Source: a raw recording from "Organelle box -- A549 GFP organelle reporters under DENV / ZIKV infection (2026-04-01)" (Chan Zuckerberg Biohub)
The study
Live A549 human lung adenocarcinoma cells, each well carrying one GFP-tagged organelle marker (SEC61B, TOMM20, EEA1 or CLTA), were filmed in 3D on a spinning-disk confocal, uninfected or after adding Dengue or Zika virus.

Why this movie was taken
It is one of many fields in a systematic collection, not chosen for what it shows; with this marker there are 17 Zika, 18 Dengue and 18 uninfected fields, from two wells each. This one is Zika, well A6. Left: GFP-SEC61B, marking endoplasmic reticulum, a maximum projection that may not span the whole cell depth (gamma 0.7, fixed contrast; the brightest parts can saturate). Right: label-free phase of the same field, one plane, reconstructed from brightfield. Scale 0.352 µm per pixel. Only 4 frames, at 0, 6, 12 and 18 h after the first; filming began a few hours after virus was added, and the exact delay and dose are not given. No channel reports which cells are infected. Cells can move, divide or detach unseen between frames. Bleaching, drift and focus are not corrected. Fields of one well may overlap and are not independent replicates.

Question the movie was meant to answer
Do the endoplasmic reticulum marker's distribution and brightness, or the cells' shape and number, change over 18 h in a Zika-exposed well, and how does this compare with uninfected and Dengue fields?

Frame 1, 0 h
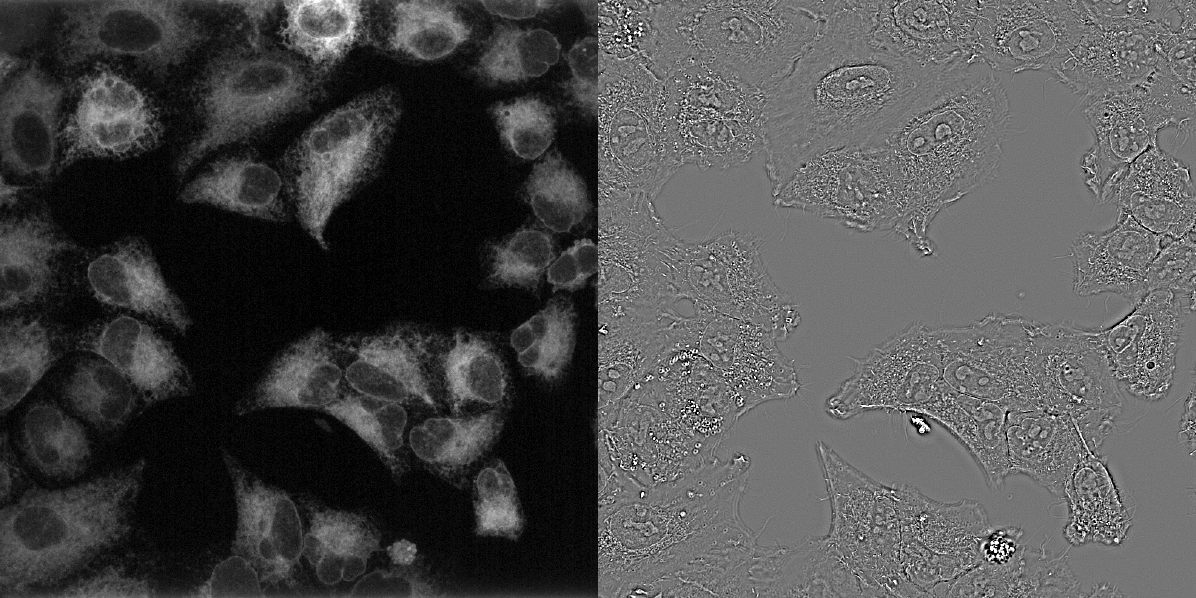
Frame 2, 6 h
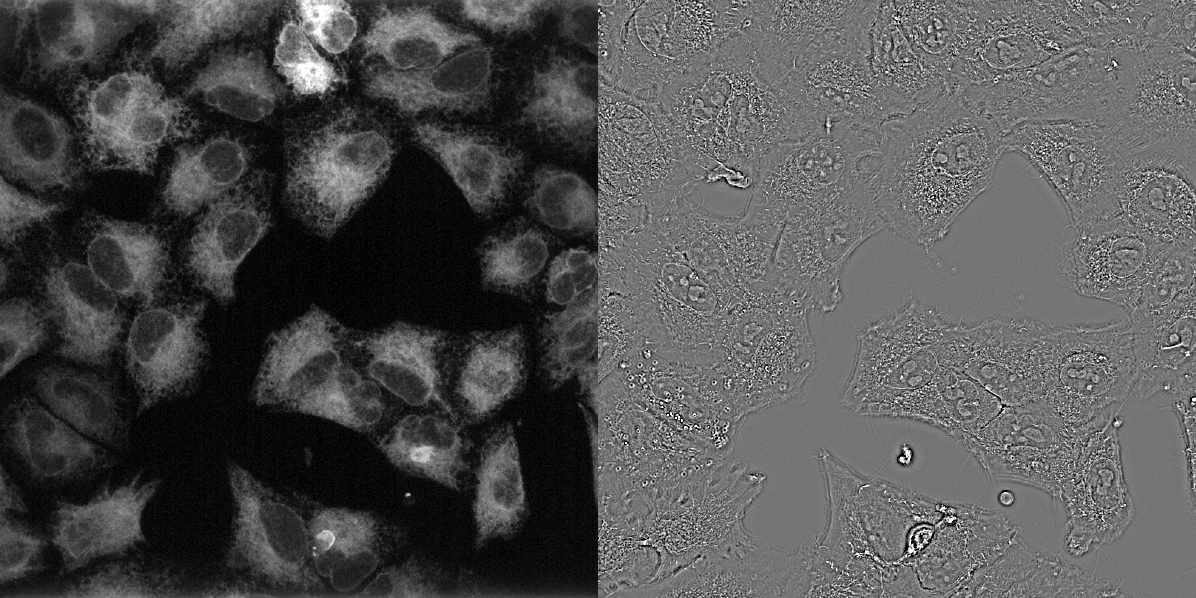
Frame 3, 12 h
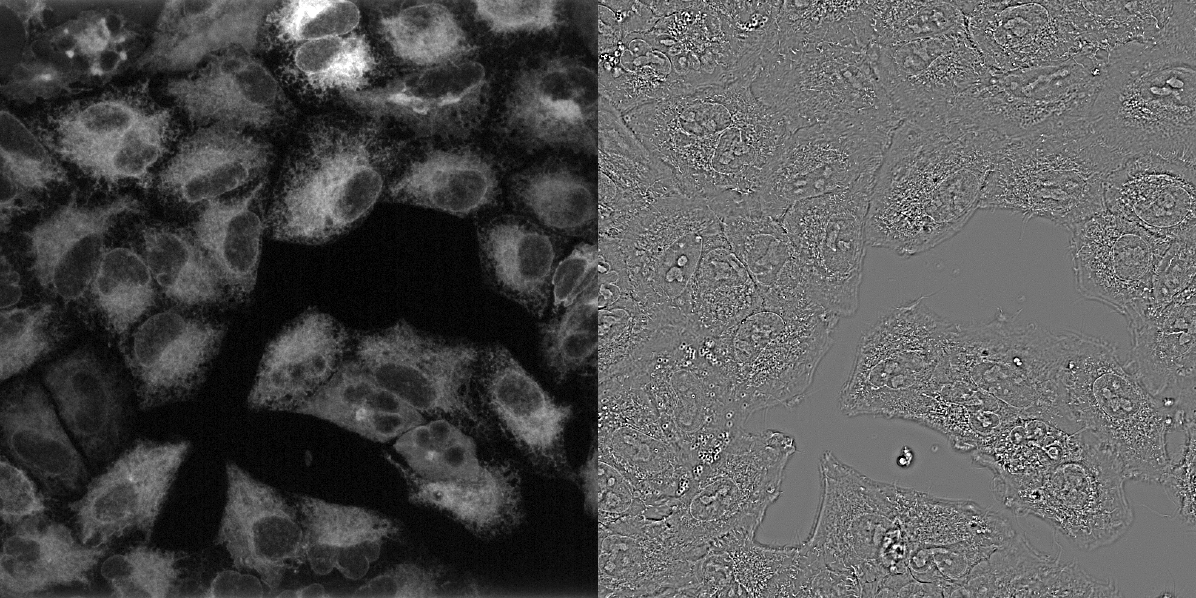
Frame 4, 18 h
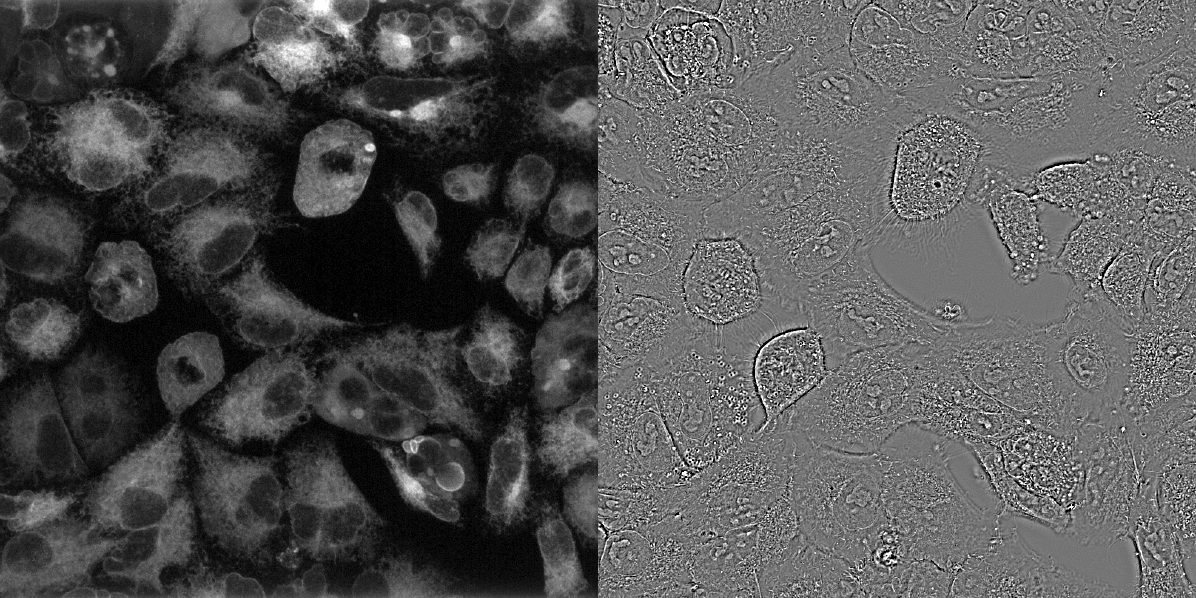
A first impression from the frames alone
A compact ER patch gives way to smooth ER, then to bright-rimmed spheres in one of two neighbours. The 6 h patch does not simply enlarge. By 12 h the probable successor and its neighbour have smooth SEC61B with only a small spot each, and at 18 h one cell shows bright rims around a large sphere and smaller bodies in dim cytoplasm. Possible processes are patch dispersal followed by ER swelling, membrane wrapping of a droplet or autophagic body, or terminal damage. The dim sphere interior fits either swollen lumen or wrapped material, because SEC61B marks the membrane. Cell identity across the 6 h gaps is inferred.

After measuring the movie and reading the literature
Dense ER patch shrinks, round ER bodies follow
In one cell of a Zika-exposed well, a dense patch of endoplasmic reticulum at 6 h is nearly gone by 12 h, and at 18 h its probable successor holds bright-rimmed round bodies in dim cytoplasm; four other cells in Zika-exposed fields show filled round bodies, but infection, cause and cell death were not tested.

No channel reports infection, nuclei or death, and frames are 6 h apart, so cause and mechanism are untested. What can be checked is whether the described sequence is in the pixels and whether it recurs.

In one cell it is, given inferred identity. At 6 h a lower-island cell with a lobed nucleus holds an unsaturated juxtanuclear SEC61B patch of 99 µm2. At 12 h its probable successor has one small spot with about a ninth of the excess signal. It and its neighbour look smooth, though my texture measure did not confirm this. At 18 h the cell has a partly rimmed sphere about 9 µm wide, smaller bodies and cytoplasm near background in places.

The first reader's "dispersal" is not supported. Summed signal fell by about 26,000 from 6 to 12 h, similar to the 22,000 patch excess, and the surrounding level barely rose. Between 12 and 18 h the sum was steady, but a maximum projection does not conserve signal and the outlines are hand-drawn.

Recurrence is limited. Filled round bodies with depleted ER appear in four hand-picked cells across three of three Zika fields, and in none of two uninfected fields; only two of the four had a clear patch at 6 h. The large hollow rim occurs in one cell and in none of five other movies. A rounded or blebbing uninfected cell has a partial rim and a small rimmed body. Many patches in the Dengue field appear to persist. The patch counter did not separate the main movie from controls.

I favour late ER breakdown, about 45%. The main rival for the sphere, about 30%, is an ER-coated nuclear lobe: three dark discs at 12 h match two discs plus the sphere at 18 h (rms 1.8 px; other pairings 10-19 px). The brighter interior and absent nucleolus speak against it, but projected membrane could brighten the interior. Phase shows no refractile droplet or clear vacuole, though it is one plane. The neighbour stays smooth without rims for 6 h, which argues against a fixed order of steps.

The nearest opened paper follows Zika ER clusters live as they merge into a central compartment. Sec61b patches, one-sided clustering in A549, vacuolation, Sec61b whorls and ER vesiculation in dying A549 are known. What may be new is a patch lost before round bodies appear, on very few cells. A nuclear dye would settle the main rival.

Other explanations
Shares are rough; 1-4 concern the large sphere, 5 the whole sequence, and they overlap.
1. ER-coated nuclear lobe or fragment: about 30%. For: three dark discs at 12 h map onto two dark discs plus the sphere at 18 h (scale 1.17, rms 1.8 px; other pairings 10-19 px). Only three points, so suggestive. Against: interior 17.5 versus 4.5 and 6.8 in the dark discs, and no nucleolus or nuclear outline in phase. Projected membrane above or below could raise the interior. Test needed: nuclear dye; not available.
2. Swollen ER lumen (paraptosis-like): about 10%. For: reported Zika-linked vacuolation. Against: no clear outline in single-plane phase. Test: luminal ER marker.
3. ER whorls: about 5% for the sphere, more possible for the small rimmed bodies. For: GFP-Sec61b labels ring-like whorls. Against: those are up to 5 µm, the sphere about 9 µm. Test: electron microscopy.
4. Wrapped droplet, autophagic body or engulfed debris: about 10%. Against: no refractile body in phase at that place, but one plane cannot exclude it.
5. Wrong tracking: about 15%. For: 6 h gaps, crowded island. Against: position beside B and multilobed nucleus.
6. Projection: overlap of cells at different depths could brighten the interior or add a rim; not excluded. Saturation, drift or bleaching alone are unlikely to create it.

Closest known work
Nearest opened, PMC10754076: live imaging of Zika ER clusters; most small clusters disappear while central ones form and grow. Same: compact ER patches in a time-lapse. Differs: no rimmed spheres or loss of the central cluster in the passages read. Left as new: one cell in which a patch nearly vanishes and rimmed bodies follow.
Also opened, in passages:
- PMC7708840: Sec61b-GFP in Zika-infected U87, dense central crescent overlapping dsRNA. Same marker; fixed cells.
- PMC13288479: one-sided clustering of Zika/WNV replication vesicles in A549, aggresome-like. Same cell line; no sphere stage in passages read.
- PMC9640912: live ER reporter in Dengue infection; passages read concern reporter cleavage.
- PMC8026990: ER-stress whorls labelled by GFP-Sec61b, rings up to 5 µm; smaller, no Zika in passages read.
- PMC11938384: A549 treated with alpha1-oleate lose peripheral ER and form ER vesicles; chemical trigger.
- PMC7508361: paraptosis-like vacuolation in Zika-infected myoblasts; cites Monel 2017 (PMC5470047, not opened).
Not opened: PMC8699624, PMC8435300.

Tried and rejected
- Box texture as an index of smooth ER: did not separate smooth from reticular cells and did not support the claim.
- Two patch counters: many hits on nuclear rims and bright perinuclear ER, also in controls; the main movie did not differ clearly from controls.
- Patch dispersal by signal conservation: not supported from 6 to 12 h.
- Whole-cell CV (0.80 to 0.39) as proof of smoothness: rejected, because the 6 h outline includes the patch and dark gaps.
- Phase registration: failed, ignored.
- Rim-like forms in uninfected fields: mostly rounded or blebbing cells, but one has a partial rim and a small rimmed body, so rims alone are not specific.

